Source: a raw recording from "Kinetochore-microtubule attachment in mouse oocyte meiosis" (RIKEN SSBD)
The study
The authors film live mouse oocytes in meiosis I to ask how the stability of kinetochore-microtubule attachments is regulated in space and time, including the role of Aurora B/C kinase.

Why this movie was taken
It is one of many raw recordings from this work, and one of two in its session, probably consecutive parts. The archive says the Aurora B/C inhibitor AZD1152 was added 3 h after nuclear envelope breakdown, but the frame of addition is not recorded and the set may include untreated controls, so treatment of this oocyte is unsure. Left: confocal fluorescence, maximum projection of 17 planes 1.5 µm apart; green is mEGFP-CENP-C (kinetochores), magenta is H2B-mCherry (chromosomes). Right: transmitted light, middle plane only. 150 frames, about 5.14 min apart, 0 to 766.4 min; the meiotic stage at time 0 is not recorded. Field 30 µm, 0.119 µm per pixel. Projection hides depth; microtubules are not labelled. Whole-field jumps are probably microscope re-centring. Images are smoothed, gamma 0.8, fixed contrast, bleaching uncorrected; one missing frame is black. Not selected for content, so it may be uneventful.

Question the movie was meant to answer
How do the chromosomes and their kinetochores move and become arranged over time in an oocyte from the AZD1152 session, and do the chromosomes separate?

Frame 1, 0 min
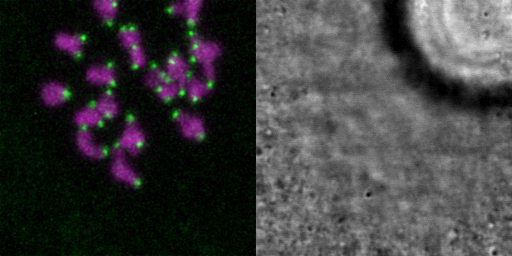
This mouse oocyte is in meiosis I, in prometaphase. How long ago its nuclear envelope broke down is not recorded. Its chromosomes are condensed, but they are not yet aligned into a plate. H2B-mCherry marks separate, stubby bodies scattered over more than 20 µm, and the group runs past the field edge. Transmitted light shows no nuclear envelope around them; the large round body nearby is probably an injected oil droplet.

A mouse oocyte normally carries 20 bivalents, each a pair of homologues joined by crossovers and arm cohesion. The sister kinetochores of each homologue act together, so a well-oriented bivalent is pulled from its two ends toward opposite poles. mEGFP-CENP-C here marks kinetochores at the ends of stretched or curved bivalents. Others, such as the outlying ones, carry their kinetochores on the side facing the group's interior, so few look co-aligned on a common axis. That would fit kinetochores facing a spindle that is not yet clearly bipolar, though microtubules are unlabelled and projection hides depth.

In other work, oocyte spindles assemble without centrosomes, and Aurora B/C destabilises incorrect attachments so that bivalents can reorient. The session probes that correction with AZD1152, but whether this cell was treated is unknown. The test is whether the bivalents biorient, congress and then separate.

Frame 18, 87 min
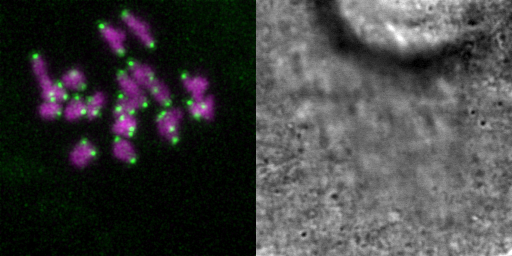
The oocyte is still in prometaphase. Its bivalents are being turned and stretched, but they are not gathering into a plate. By 41 to 57 min several neighbours in the denser group lie nearly parallel, drawn out with CENP-C spots at opposite ends. At 87 min the two outermost bivalents share a similar oblique axis, one about 5 µm from kinetochore to kinetochore. Such stretching suggests pulling toward opposite poles while chiasmata and arm cohesion hold the homologues together, so a bipolar spindle axis is probably emerging.

Biorientation is uneven. Some peripheral bivalents stay rounded, with both kinetochores facing the group's interior, as if both were drawn toward the same pole or only weakly attached; projection could also foreshorten a tilted pair. The group looks tighter at 57 min but loosens again by 72 min and still spans about 20 µm, so there is no lasting congression. No homologues have clearly separated. Slow early progress and disturbed attachment correction could both explain this, so it does not reveal whether AZD1152 was present.

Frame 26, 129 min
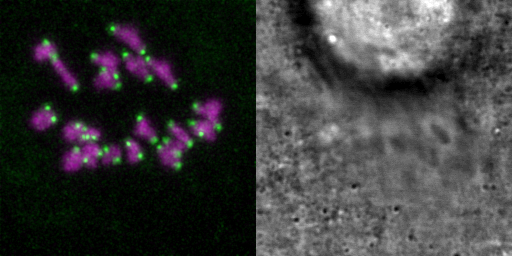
The bivalents have moved outward into a ring around a chromosome-free centre, probably the prometaphase belt. A cleared space appears among them by about 103 min, and by 113 to 129 min the group from the middle has spread to the rim, leaving an open interior in a ring about 20 µm across. In other work on mouse oocytes, such a belt forms as chromosomes move along the spindle surface toward the rim of its future equator (PMC12457643); the spindle is unlabelled here.

Many bivalents on the upper and right sides now lie parallel, with CENP-C at both ends along the oblique axis seen earlier. Seeing both the ring and these stretched pairs suggests a tilted spindle. At the upper left, a stretched bivalent and a rounded neighbour abruptly trade appearance between 118 and 123 min: the outer one is now rounded, and the inner one is drawn out to about 4.5 µm by 129 min. Either they slid past each other or the stretched one lost one attachment and recoiled, so biorientation here is still reversible.

The lower-left bivalent keeps both kinetochores facing the interior while its chromatin points outward through 113 min. This could reflect attachment along the spindle's side, so pull toward one pole is less certain than I suggested. No homologues have clearly separated.

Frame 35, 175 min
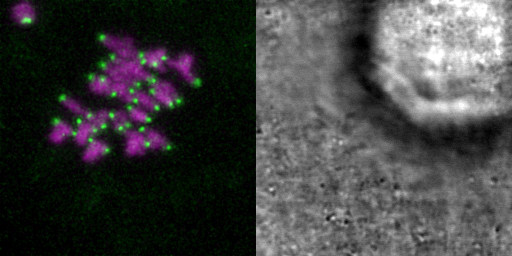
The oocyte is drawing its bivalents into a loose metaphase-like band while one is left out. The ring narrows from about 144 min, and its open centre is lost by 159 to 165 min. By 175 min most bivalents form a band, still about 19 µm long, lying roughly across their shared oblique kinetochore axis. That suits biorientation and congression on a bipolar spindle. However, the spindle could also be rotating so that the belt is seen more edge-on, which projection cannot exclude.

The bivalent at the upper left moves away along roughly the same axis, gaining about 5 µm on its elongated neighbour by 144 min, then drifting more slowly. It keeps two CENP-C spots, so it is probably a whole bivalent rather than a separated homologue. By 175 min both kinetochores lie together on its side toward the spindle, with chromatin trailing outward. Both are probably held by the nearer pole, an error needing detachment and reorientation. Such errors also occur in untreated oocytes, so this does not show that AZD1152 was present.

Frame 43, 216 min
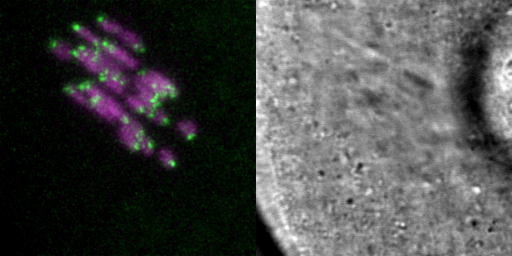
The oocyte has probably entered anaphase I between 201 and 211 min, just after its stray bivalent reoriented. Until 195 min most bivalents stay in the band while the stray one travels back, and its paired CENP-C spots move apart. By 201 min one faces outward and one toward the group, so one kinetochore has probably released the near pole and caught microtubules from the other. Working error correction argues mildly against strong Aurora B/C inhibition, but does not settle treatment.

The chromosomes then spread along the spindle axis, reaching about 20 µm at 216 min. CENP-C gathers toward both sides, and two small bodies lead toward the lower-right pole, each with a single poleward spot, as expected for separated homologues. Separase is probably cleaving arm cohesin. Separation is uneven: one bivalent at the upper edge is still stretched over about 6 µm with CENP-C at both ends, and chromatin with kinetochores remains midway.

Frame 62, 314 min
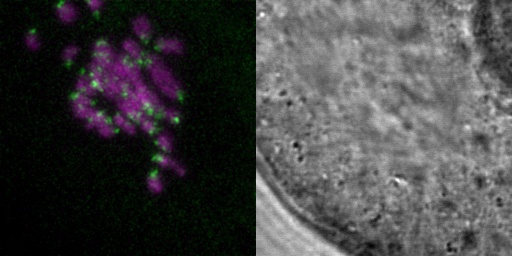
The oocyte carries anaphase I into an attempted polar body extrusion, loses the bulge within minutes, then regathers its chromosomes and starts another round of attachment. At 231 min one kinetochore-rich group lies inside a cortical bulge and the other in the main cytoplasm, but chromatin still bridges them. The bulge flattens by 237 min, and at 242 min one compact cluster about 11 µm long lies in the cytoplasm beside a crumpled cortex. By 247 to 252 min it has two lobes, the cortex is nearly smooth, and the total H2B-mCherry and CENP-C signals are close to those at 231 min, so the two sets have probably rejoined. In other work, mouse oocytes with disrupted Aurora B and C activity begin to extrude a polar body and then retract it (PMC3937256), but lagging chromatin could also block cytokinesis, so treatment remains unsure.

The cluster becomes a ring at 262 to 273 min, loosens, and by 314 min scatters chromosomes well beyond its core. Most outliers that stand alone have CENP-C facing inward and chromatin trailing outward, so they are probably separated homologues (paired sister chromatids) attached to a newly forming, meiosis II-like spindle. They have not aligned.

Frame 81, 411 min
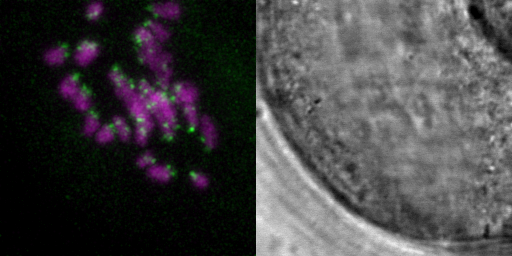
The oocyte keeps pulling on its regathered chromosomes without aligning them. The core at 314 min loosens, and between about 334 and 355 min a few slender bodies lie parallel inside it, drawn out over several micrometres with CENP-C at a tip, as if a spindle axis briefly pulls on them. From 381 min separate chromosomes line the left and lower flanks, with partly cleared space between them and a smaller, still crowded centre. The group remains over 20 µm across, with some chromosomes near or beyond the field edge, and no plate forms.

Most flank chromosomes turn their CENP-C toward the interior and trail chromatin outward. Several show two neighbouring spots on that same side, probably sister kinetochores held by centromeric cohesion but not pulled to opposite poles. Both may be attached to one pole, with forces on the arms pushing chromatin outward. A monopolar or poorly focused spindle could produce this, as could a bipolar one with uncorrected errors; microtubules are unlabelled. Impaired Aurora B/C correction would fit, but so would a spindle overloaded with both chromosome sets after failed division. The visible cortex forms no lasting bulge, and there is no sign of a second anaphase.

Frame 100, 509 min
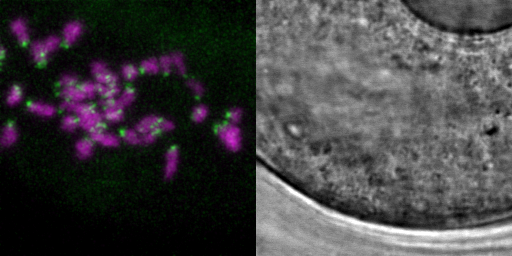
The oocyte now probably has a bipolar, meiosis II-like spindle, but many chromosomes sit at its ends. By 442 min the outliers have sorted into two groups on opposite sides of the core, stretching the array to about 30 µm and past the field edge, and this arrangement lasts to 509 min.

CENP-C suggests where the poles are. Around the left group at 509 min, kinetochores face a shared chromosome-free spot, including that of an elongated chromosome on the core side. The right group also tends to turn CENP-C inward, less clearly. This makes the monopolar spindle I raised at 411 min less likely. Sister kinetochores there are probably held by one pole and not released, as poor Aurora B/C correction or an overloaded spindle would allow.

This does not look like anaphase: a large core stays between the groups, loosening by 509 min into strings of chromosomes on the right, and no polar body forms. Whether sister chromatids have come apart cannot be resolved.

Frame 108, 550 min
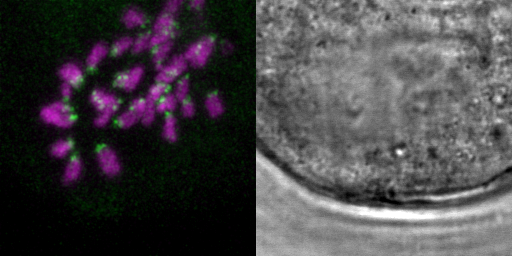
The oocyte's spindle has probably turned while keeping at least one focused pole, and its chromosomes are still being held at that pole rather than aligned. The core loosens by 525 to 535 min into separately visible chromosomes, and the array's long axis tilts by about 40 degrees. Its left flank swings downward, while its other end rises past the field edge by 550 min. Spindle rotation in three dimensions could produce both changes, so the opened core need not mean that chromosomes have pulled apart.

At 540 min nearly all the flank chromosomes that stand alone turn CENP-C inward. By 545 to 550 min an arc of them at the lower left surrounds a mostly chromosome-free spot, with chromatin trailing outward. This strengthens the case for a pole there, with sister kinetochores probably attached to it together. The opposite pole is less certain, because few kinetochores share a clear focus on that side.

Chromosomes still fill the middle without forming a tight plate, and no second anaphase or polar body appears. Persistent polar attachment fits poor Aurora B/C correction or an overloaded spindle, leaving treatment unsure.

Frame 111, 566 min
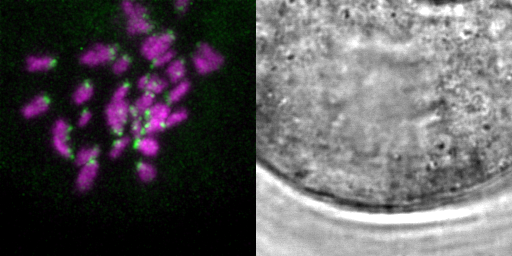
The oocyte's spindle is probably still turning, and its chromosomes remain attached without aligning. At 556 min the array lies as a narrow oblique band, with a few separate chromosomes below it. By 561 to 566 min it has opened into a broad fan of loosely spaced chromosomes on the left and a crowded core on the right. A change this large within two frames is more easily explained by rotation, with some chromosome movement, than by all the chromosomes reattaching.

Left-flank chromosomes still turn CENP-C toward the interior and trail chromatin outward, but by 566 min several upper ones point toward the core rather than the lower-left clearing. Several core chromosomes also carry CENP-C on their inner side, giving a partial rosette. This weakens the single lower-left focus I favoured at 550 min: the pole may be tilted toward the viewer, broad or poorly focused. Inward-facing kinetochores suggest persistent attachment to one pole, without clear biorientation. The cortex stays smooth, and no second anaphase is visible.

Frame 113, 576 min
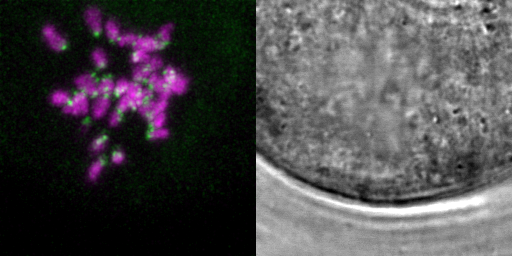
The oocyte's chromosomes draw closer in projection but still do not align, probably because the spindle keeps turning, with some real movement too. At 571 min the flank chromosomes are still well separated around a dense core. By 576 min many have merged with it into a branched cluster, and the group shortens from about 27 to 20 µm along its longest axis. A change this quick need not mean congression. One CENP-C patch below the left branch has only faint chromatin beside it, perhaps a chromosome near the edge of the imaged volume.

The remaining outliers, at the upper left and below, still turn CENP-C inward and trail chromatin outward, so one-sided attachment probably persists. CENP-C also lines two gaps, one above the left branch and one beneath the core, where the right branch's tip faces inward. This makes a single central rosette less convincing; several weak foci, or two tilted poles, remain possible. No plate, second anaphase or cortical bulge is visible.

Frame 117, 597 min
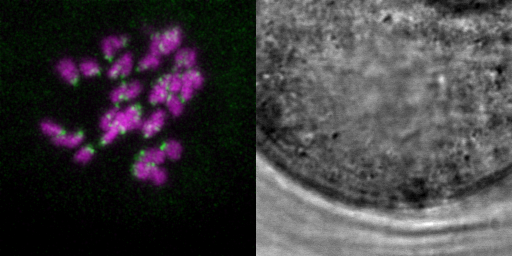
The oocyte is still pulling its chromosomes from the kinetochore side without aligning them, and the crowded core has now loosened. The branched cluster breaks into short strings and separate chromosomes by 586 min, and by 597 min gaps run through most of the group, although its upper right side stays crowded. Because the array stays about 18 to 20 µm across, this is a rearrangement inside the spindle, probably with continued rotation, rather than two sets moving apart.

CENP-C still sits on the inner side of most left-flank chromosomes. At 592 to 597 min a central chromosome, or a short chain of them, tapers toward the lower left with a bright CENP-C spot at its tip, while the lower-left chromosomes turn theirs toward it. Opposed kinetochores this close suggest pull toward a shared local focus, perhaps a small or split pole, which favours the several weak foci raised at 576 min. Contacts between neighbouring chromosomes could look similar in projection.

No plate, second anaphase or cortical bulge appears, and whether sister chromatids have separated remains unresolved.

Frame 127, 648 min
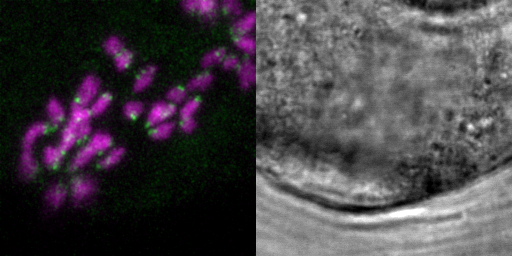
The oocyte's chromosome array lengthens sharply, but this is probably a bipolar spindle elongating or tilting into the image plane rather than a clean second anaphase. At 607 min chromosomes ring a central cluster with CENP-C facing inward, supporting the local focus proposed at 597 min. From 612 min the array stretches, and by 622 min a gap sets an upper row apart. By 648 min it spans about 30 µm from a dense lower-left group to others leaving the field at the upper right.

Several lower-left chromosomes now lie parallel to this axis, suggesting strong pull along it, while outliers there still turn CENP-C inward, as if held by that pole. The middle chromosomes face different ways, so the two sets have not cleanly parted.

Beneath the cortex beside the lower-left group, a paler zone appears at 648 min. It may be a granule-poor cortical response to nearby chromatin, as in other mouse oocytes, but one frame cannot show that extrusion has begun.

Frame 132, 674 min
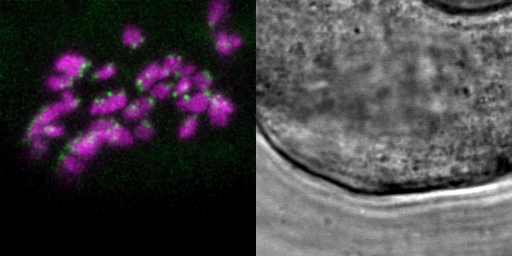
The oocyte has not followed its spindle lengthening with a second anaphase: its chromosomes regroup in the middle while the array stays long. The array measures about 30 µm at 653 min, when it fits the field, and still about 28 µm at 664 to 674 min. By 664 min the chromosomes form loose left, middle and right groups. The middle and right groups then join by 669 min, and at 674 min a broken band remains, with outliers beyond its upper right side. The lasting length favours a long spindle lying near the image plane, but its chromosomes shuffle along it instead of leaving the middle for the two ends.

The lower-left outliers keep CENP-C on their inner side through 664 min. By 674 min they are less distinct, and the outermost chromatin there carries CENP-C at its far ends, as if facing a pole nearer the cortex. The upper-left cluster still faces inward, so attachment remains mixed.

The pale zone stays next to the cortex to 658 min and becomes less distinct. At 674 min a similar zone overlies the left group itself, partly separated from the cortex by granular cytoplasm. A cortical response is therefore less certain, and no bulge forms.

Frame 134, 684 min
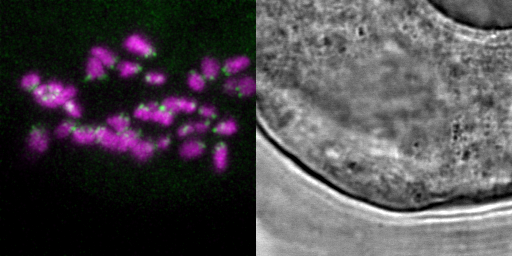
The oocyte's spindle has probably turned again and shifted inward, its chromosomes still held around its body rather than aligned. Allowing for a whole-field shift of about 2 µm, the lower-left chain backs away from the cortex by a few micrometres, though one chromosome stays near it. By 684 min the lower chromosomes form a flatter chain, while an upper row stands apart across a wide chromosome-free space.

Most upper chromosomes turn CENP-C down or toward the middle, and the lower and central chains carry it mainly on their upper edges. Kinetochores on both sides therefore face the cleared space, probably spindle interior or a tilted pole. A smoother, granule-poor oval in transmitted light overlaps it, as expected if a spindle excludes organelles. The pale zone again overlies the lower chain, now with about 5 µm of granular cytoplasm separating it from the cortex, so it more likely marks chromatin or the spindle's edge than a cortical response.

The array, about 28 µm long, reaches the field edge; the two rows look like opposite flanks, not anaphase sets.

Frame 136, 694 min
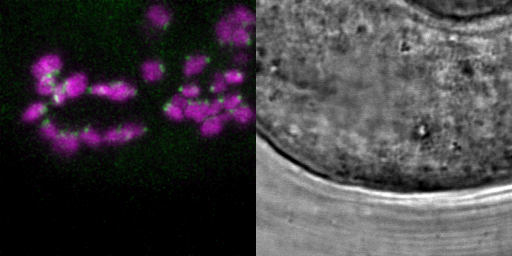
The oocyte's chromosomes are dividing into a left and a right group, but this looks like uneven holding along a distorted spindle rather than a second anaphase. At 689 min the lower chain's left part carries a row of CENP-C spots along its upper edge. By 694 min this chain and an upper row enclose a lens-shaped clear space, probably one lobe of the spindle. At the left end, several chromosomes turn CENP-C toward a shared spot, so a pole there again seems likely.

A gap of a few micrometres now separates the right cluster. In anaphase, kinetochores should lead outward, yet several bordering the gap face into it. Rotation could also open it in projection.

An elongated body in the upper row, about 5.5 µm long, has CENP-C at both ends. It may be an unseparated bivalent pulled both ways, or two chromosomes end to end. The cortex shows no extrusion bulge.

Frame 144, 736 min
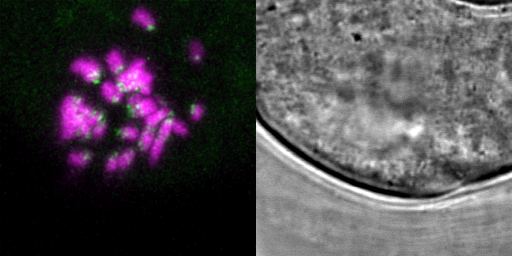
The oocyte's two chromosome groups widen their gap and then come back together, so this was not a second anaphase. At 700 min the end of the left group's lower chain is drawn into a thin strand about 8 µm long toward the right group, with CENP-C near its tip, but the strand is gone by 705 min. By 710 min a left and a right group stand clearly apart, with several chromosomes between them and an array that runs past the field edge. By 720 min they form one loose, open array, and by 730 to 736 min most have drawn into a crowded cluster about 15 µm across, leaving a few outliers. Spindle rotation into a more end-on view probably explains part of this, but some chromosomes have also changed neighbours.

At 736 min many chromosomes turn CENP-C toward chromosome-free gaps within the cluster. Slim rods at its lower right run parallel, with CENP-C mainly at their upper ends, as expected if kinetochores lead and arms trail. Shared local foci and one-sided attachment therefore still seem likely. The elongated body at 694 min appears as two unequal bodies by 700 min, so it was probably two chromosomes end to end, although a pair pulled apart cannot be excluded.

A shallow cortical notch appears by 730 min, but it encloses no chromosomes, so extrusion is not established.

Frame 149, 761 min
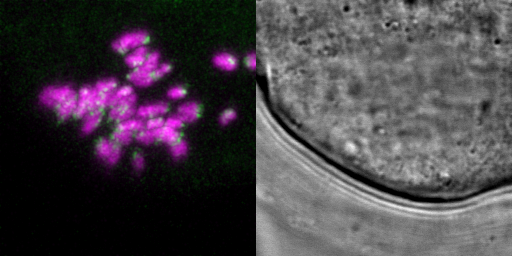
The oocyte is still rearranging its chromosomes without aligning or separating them, and it nears the end of the recording with no second anaphase. The crowded cluster opens into two oblique strings by 746 min, lies in stacked rows at 751 to 756 min, and then spreads into a branched array at 761 min. Such fast remodelling again suggests a turning, distorted spindle, with some chromosome sliding.

Kinetochore direction changes too. At 746 min the two upper outliers turn CENP-C toward the group, and at 751 min CENP-C lines the lower edge of the upper cluster and a small gap at the left. By 761 min several right-hand chromosomes carry CENP-C on their outer ends, toward a clear space bordered by the right outliers. A pole or local focus may lie there, although kinetochores elsewhere share no common direction.

The shallow cortical notch remains without enclosing chromatin, so extrusion is still unsupported. Persistent misalignment fits poor attachment correction or an overloaded spindle, leaving AZD1152 treatment unproven.

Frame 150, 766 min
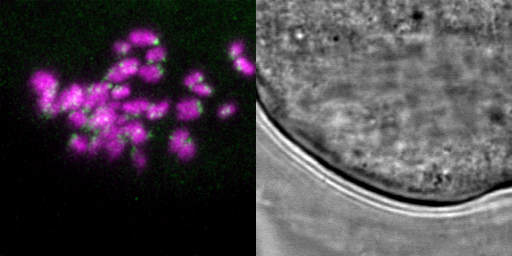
The oocyte ends the recording with its chromosomes still attached but unaligned, and without a second division. In the last five minutes the upper string and the right side of the branched array loosen into separate bodies, while the lower-left core stays crowded. Outliers already lay at the right, so this is local spreading, probably with some spindle rotation, rather than two sets moving apart.

Several upper chromosomes now carry CENP-C on their right ends or facing sides, and one right-hand chromosome keeps it on its outer edge. This supports a pole or local focus toward the right, but only weakly: lower chromosomes instead turn CENP-C up toward the core. The notch still encloses no chromatin.

Overall, the oocyte probably began separating homologues at 201 to 231 min, failed to retain a polar body, and then never formed a stable metaphase plate. Poor attachment correction, including Aurora B/C inhibition, or a spindle overloaded after failed division could explain this; sister separation remains unresolved.

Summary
In this oocyte, spindle microtubules, unlabelled here, presumably pull each bivalent by its kinetochores until homologues face opposite poles; loss of arm cohesion then lets them part. Scattered bivalents at 0 min were stretched by 41 to 87 min, formed a prometaphase belt-like ring by 113 to 129 min, and drew into a loose band by 175 min. A stray bivalent, with both kinetochores probably held by one pole, reoriented by 201 min. Anaphase I probably began between 201 and 211 min, and at 231 min one chromosome set lay in a cortical bulge, still bridged to the other. By 242 min there was one cluster beside a crumpled cortex, and no polar body was visible afterwards. The two sets probably rejoined, because H2B and CENP-C signal was kept and later frames show about 25 to 30 separate bodies at once, against 18 to 20 before anaphase. From 262 to 273 min the cluster opened into a ring and then scattered, and many chromosomes kept CENP-C facing inward with arms trailing outward, which suggests one-sided attachment. Until 766 min they rearranged repeatedly, probably with spindle rotation, without a stable plate or second anaphase.

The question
The movie answers this partly. Bivalents moved from scatter (0 min) through a ring (129 min) to a loose band (175 to 195 min). Homologues probably began separating at 201 to 231 min, but bridging chromatin and the single cluster at 242 min indicate that division was not completed. Afterwards chromosomes scattered (314 min), sat in inward-facing fans (566 min) or along opposite sides of a clear space (684 min), and ended unaligned (766 min). No lasting second separation appeared. Another oocyte of the session behaved alike: it bulged at about 170 to 175 min, lost the bulge by about 185 min and then scattered its chromosomes. Projection, chromosomes leaving the field and unlabelled microtubules leave attachments and sister separation uncertain. This pattern fits Aurora B/C inhibition, but with treatment unknown it cannot be assigned to it.

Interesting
First, the oocyte apparently reversed polar body extrusion between 231 and 247 min. Mouse oocytes with disrupted Aurora B and C activity also begin extrusion and then retract it (PMC3937256); bridging chromatin or a weak contractile ring could do the same. I am fairly confident of the retraction, because the chromosome signal was kept and another oocyte of the session repeated it, but not of its cause. Imaging the whole oocyte with membrane, myosin II and tubulin markers, with and without AZD1152, would test it.

Second, anaphase I probably began within about 10 min of the stray bivalent's reorientation (195 to 211 min). The checkpoint may have been waiting for it, or the timing may be coincidence, since mouse oocytes can tolerate some misalignment (PMC3898714). Confidence is low; Mad2 and securin reporters across many oocytes, with and without Mps1 inhibition, would test it.

Third, after the failed division, kinetochores repeatedly faced shared clear spots (509, 550, 694 min), suggesting shifting or split poles in a spindle carrying both chromosome sets. Confidence is low to moderate. Labelled tubulin and pole proteins, compared with untreated oocytes whose cytokinesis is blocked, would separate overload from poor attachment correction.

